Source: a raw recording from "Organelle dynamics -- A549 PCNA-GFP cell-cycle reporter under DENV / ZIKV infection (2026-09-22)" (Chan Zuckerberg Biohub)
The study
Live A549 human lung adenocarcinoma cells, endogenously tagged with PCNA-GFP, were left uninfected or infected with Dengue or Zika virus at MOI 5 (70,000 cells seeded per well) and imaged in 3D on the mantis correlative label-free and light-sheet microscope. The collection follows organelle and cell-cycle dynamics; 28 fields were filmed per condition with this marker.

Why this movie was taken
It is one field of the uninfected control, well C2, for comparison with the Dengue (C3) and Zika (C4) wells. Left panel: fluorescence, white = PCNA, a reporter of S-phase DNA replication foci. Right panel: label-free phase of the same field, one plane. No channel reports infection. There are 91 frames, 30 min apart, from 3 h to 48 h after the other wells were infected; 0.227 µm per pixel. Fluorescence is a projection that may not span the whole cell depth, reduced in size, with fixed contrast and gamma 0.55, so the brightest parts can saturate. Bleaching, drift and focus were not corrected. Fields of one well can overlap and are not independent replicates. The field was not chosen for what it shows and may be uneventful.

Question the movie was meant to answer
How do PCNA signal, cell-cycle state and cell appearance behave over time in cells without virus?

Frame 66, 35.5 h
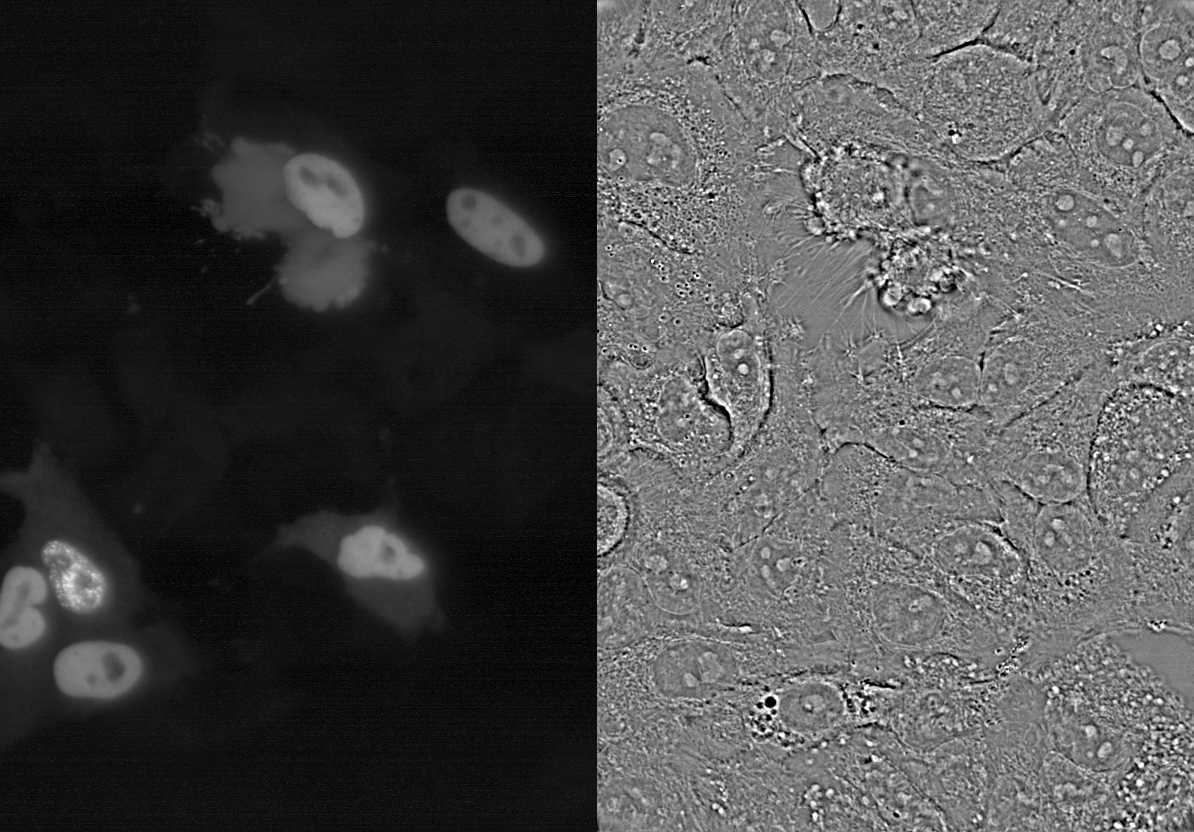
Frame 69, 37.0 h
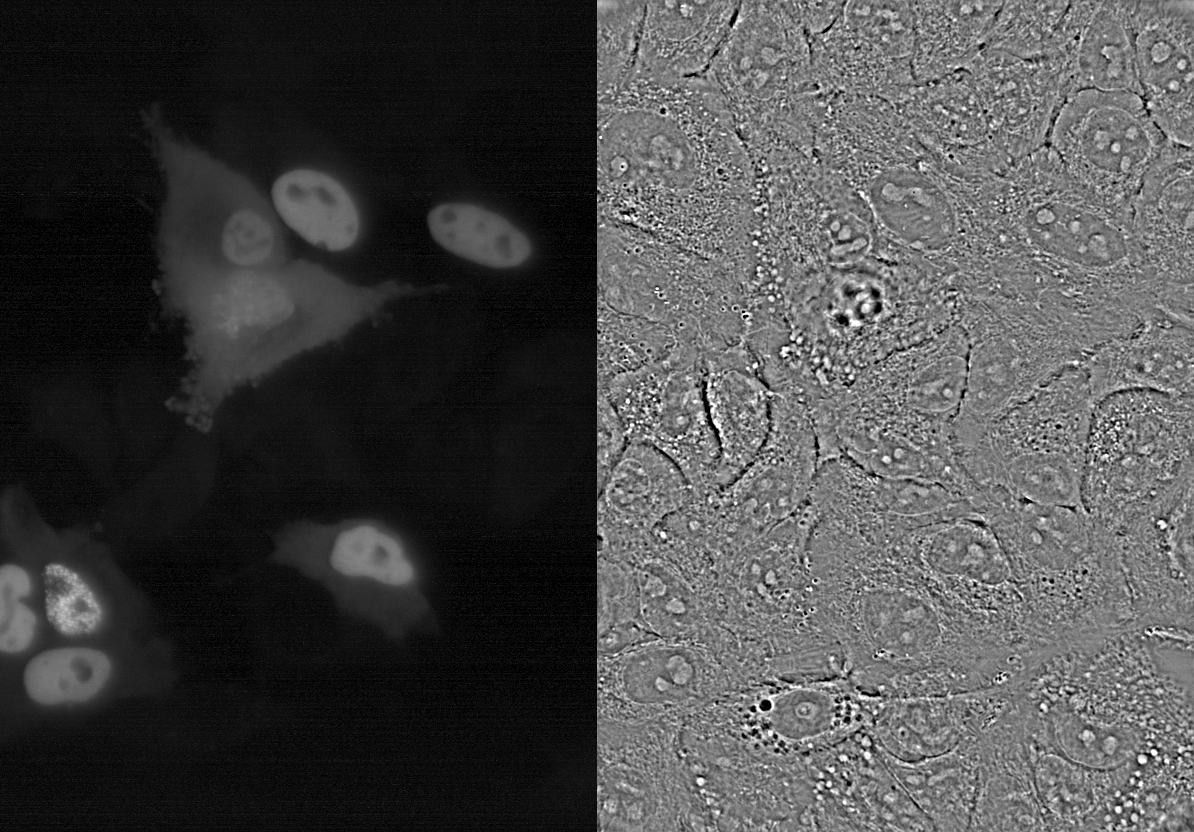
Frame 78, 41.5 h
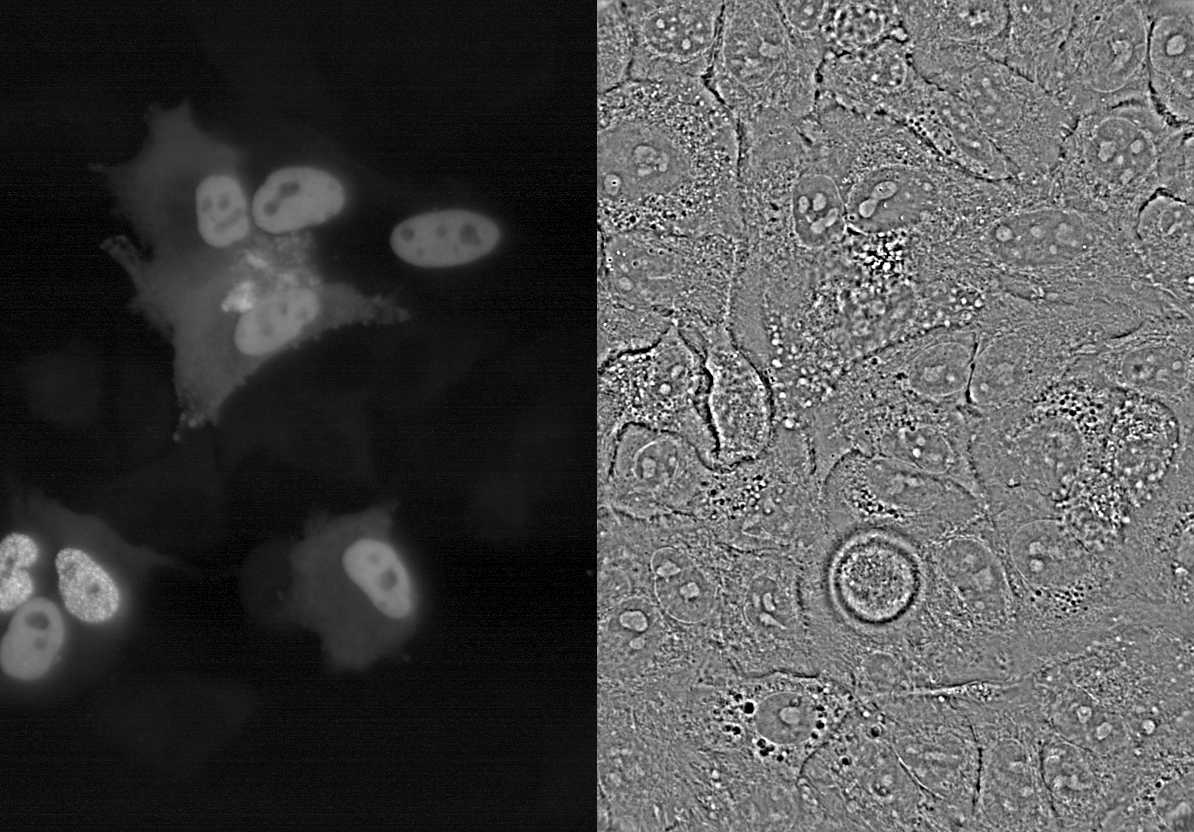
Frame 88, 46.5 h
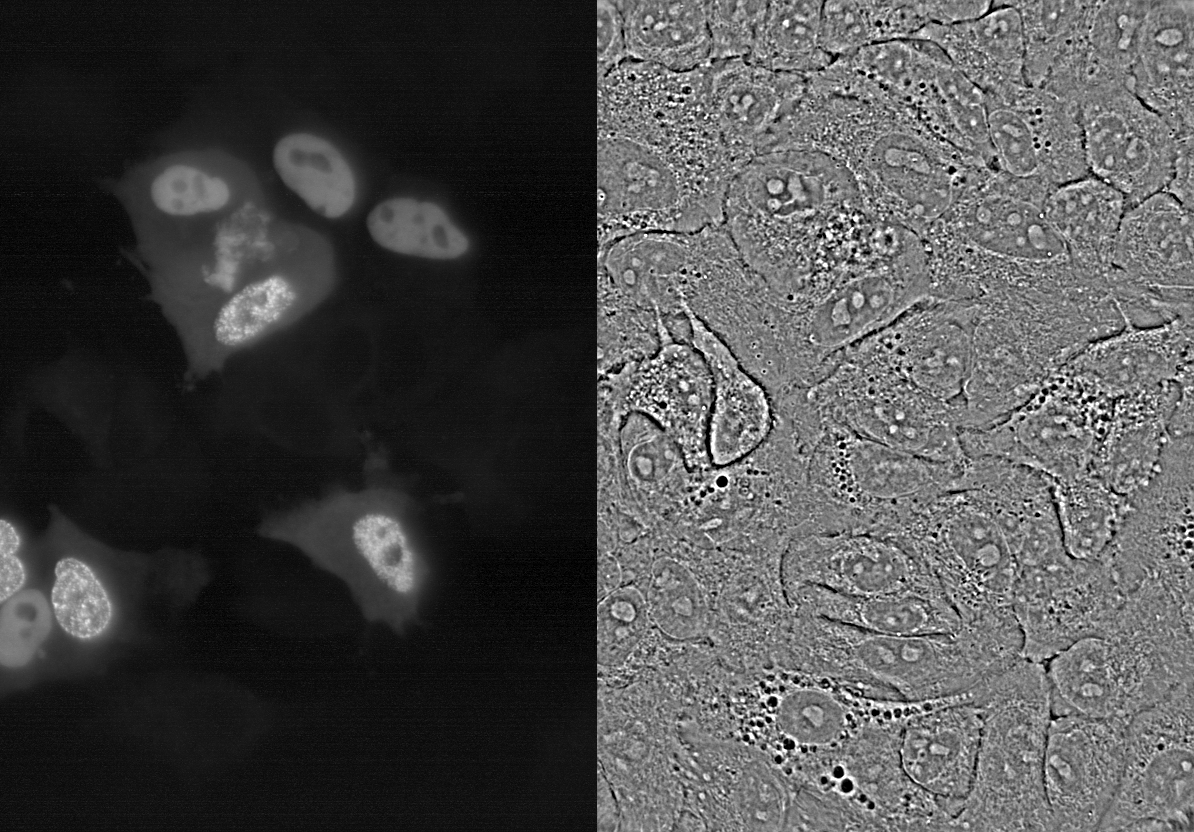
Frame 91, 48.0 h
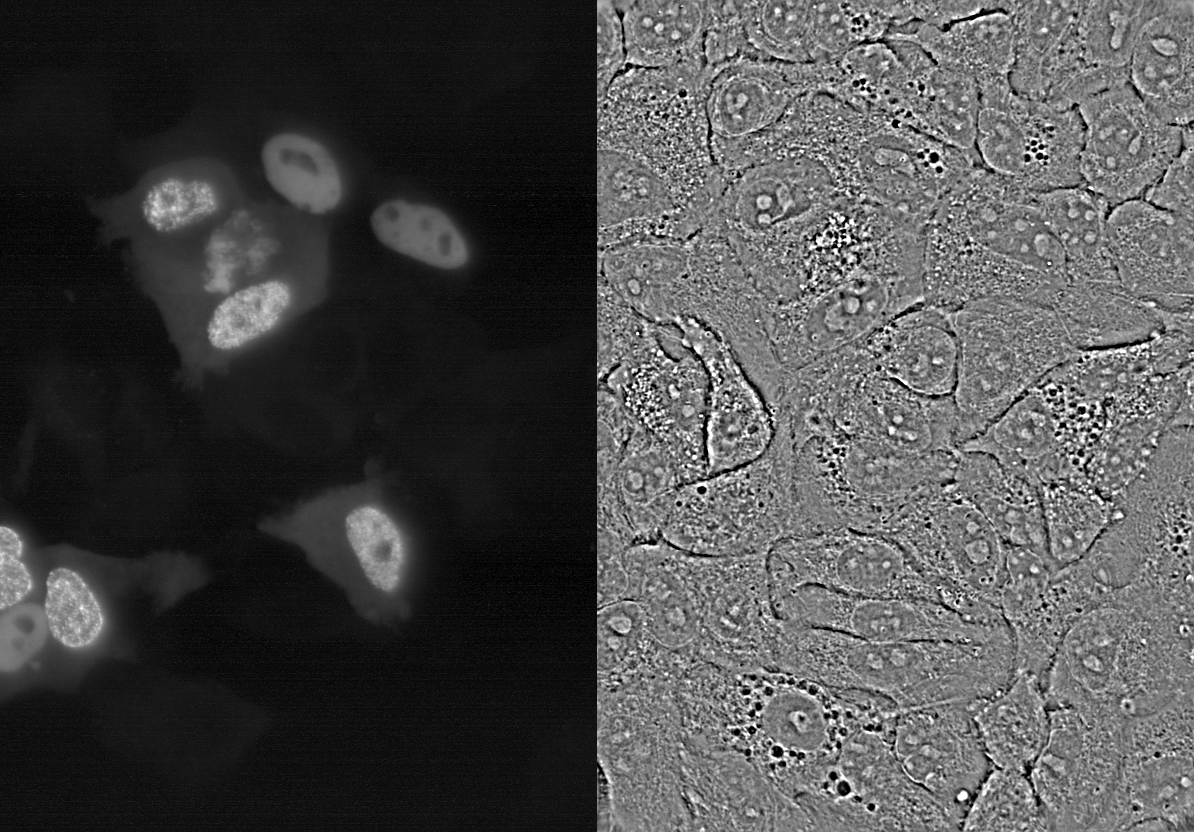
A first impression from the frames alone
Corpse-derived PCNA clumps brighten, spread into an irregular perinuclear network and stay fluorescent for about 12 h. Frames: the remnant is banded at 36 h, breaks into clumps that brighten by 40 h, and persists as an irregular network to 48 h while the vacuolated phase cluster disperses. Established: GFP is dimmed by acid, so an acidifying phagosome should lose signal. Inference: the corpse may be held in a non-acidified compartment, may have leaked PCNA into host cytosol, or may be collecting host PCNA. Compaction or movement into better focus could also raise peak brightness.

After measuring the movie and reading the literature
Dead-cell remnant becomes glowing clumps after division
In one event, after a cancer cell divided with a dead cell's fluorescent remains beside or inside it, a patchy cluster in the same place looked brighter for about six hours and still glowed twelve hours later, but the film cannot tell real brightening from the remains moving into the imaged depth.

The deciding tests could not be run: there is no z-stack, membrane, pH or damage marker, so neither true brightening nor engulfment can be established. What follows describes one event in one of six movies viewed.

In this uninfected field a PCNA-GFP-positive cell is rounded and dying by about 9-11 h. Its remnant drifts over the monolayer and dims, from 729-1187k integrated units at 12-16 h to about 390k at 34.5-35 h, when it lies beside a PCNA-positive cell about to divide.

That cell divides at 35.5 h. At 36 h the remnant is a compact banded body by the lower daughter's nucleus. By 38 h a granular mass fills the same place, at 39-42 h it holds bright clumps, and an irregular cluster persists at 48 h. The reader's description holds for the projected images. Scaled clump signal above cytosol rises from 134k to about 600k and falls to 264k; p99 goes 259, 472, 369.

Much of this could come from projection. At 35.5 h the corpse disappears from the fluorescence: no pixel in the lower daughter exceeds 180, against about 800 before and 860 after. Phase shows out-of-focus rings giving way to in-focus granules as the clumps brighten, and the host pair's own total rises as it flattens. Field-wide dimming of 15-20% exaggerates the raw rise. Compared with the pre-division corpse the net gain is only 1.5x integrated, while this corpse and one in C2_0178 fluctuated by 1.4-1.8x with no division.

Some results go against a pure depth explanation. The remnant's p99 stayed at 217-271 from 24 to 37 h and then reached 472-483, and reference-nucleus sharpness did not change.

Loss of acidity, host PCNA binding and a non-acidified compartment all remain untested. Binding of host PCNA is less favoured because clumps fade after 42 h while host nuclear PCNA rises. Persistence alone does not show a neutral compartment.

No repeat was seen in five other movies, sampled sparsely, and none offered a corpse carried through a division. The nearest opened paper, PMC7822940, tracks pH around dying engulfed cells and reports continued acidification; PMC9813420 reviews breakdown of phagolysosomes into smaller bodies. What is left is a single descriptive case of a corpse remnant followed across a division, with an unexplained brightness change.

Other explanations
(1) Leak or rupture of an acidic compartment restoring GFP: about 0.15. For: long dimming before the rise; integrated signal after it (580-863k above cytosol) falls within or below the early 729-1187k, though the two use different background subtraction, and without cytosol subtraction the later value is 1312k. Against: no pH or damage marker; the early dimming includes bleb loss and depth changes.

(2) Host PCNA collecting on exposed corpse material: about 0.12. For: PCNA is freely cytosolic after division and clump p99 (461-472) exceeds host nucleoplasm (228) at frame 75. Against: clump signal falls after 42 h while host nuclear PCNA rises from 228 to 393.

(3) Non-acidified compartment: about 0.25 as a contributor to persistence; it does not explain brightening. Persistence is weak evidence because GFP is only partly dimmed by mild acidity (established knowledge).

(4) Lamp or focus drift alone: rejected as the sole cause of the 4x projected rise, since it moves references by 15-20%.

(5) Host organelle or autofluorescence: about 0.07; position and timing argue against it, but frames 69-70 are partly hidden.

(6) Remnant on top of, not inside, the daughter: about 0.3; cannot be tested here.

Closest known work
Nearest opened: PMC7822940 (passages read), keima pH tracking of cell-in-cell death. Same: a dying cell inside a living epithelial cell followed live. Differs: vacuolar pH keeps declining; no host division and no re-brightening in the passages read.

PMC9813420 (passages read): review of phagolysosome resolution by tubulation, budding and fission. Same: one large body becoming several small ones. Differs: mainly professional phagocytes, other cargo.

PMC5505699 (passages read): mitosis-driven entosis, engulfed corpses shrink. Differs: there the dividing cell is engulfed; here the host divides.

Abstract only: PMC11024195, epHero, a ratiometric probe made because ordinary labels do not separate engulfment from acidification; PMC5712531, engulfment by non-professional phagocytes.

Left as new: one descriptive example of a PCNA-GFP remnant followed across its neighbour's or host's division. No paper showing this was found, which is weak evidence because the search covers titles and abstracts only.

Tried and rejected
Automatic segmentation merged clumps with daughter nuclei, so hand ellipses and boxes were used; a first version crashed. Box edges clip some area and box size differs between frames. Lamp or focus drift alone was rejected with reference nuclei; saturation was rejected, as clump values stay well below full scale. Identity with the phase vacuole cluster was tested and not supported consistently. The stated refutation (flat or falling integrated signal throughout) was not met in projection, but projected sums are not volume integrals, so this does not establish real brightening. A search for PCNA on cytoplasmic DNA found nothing matching.

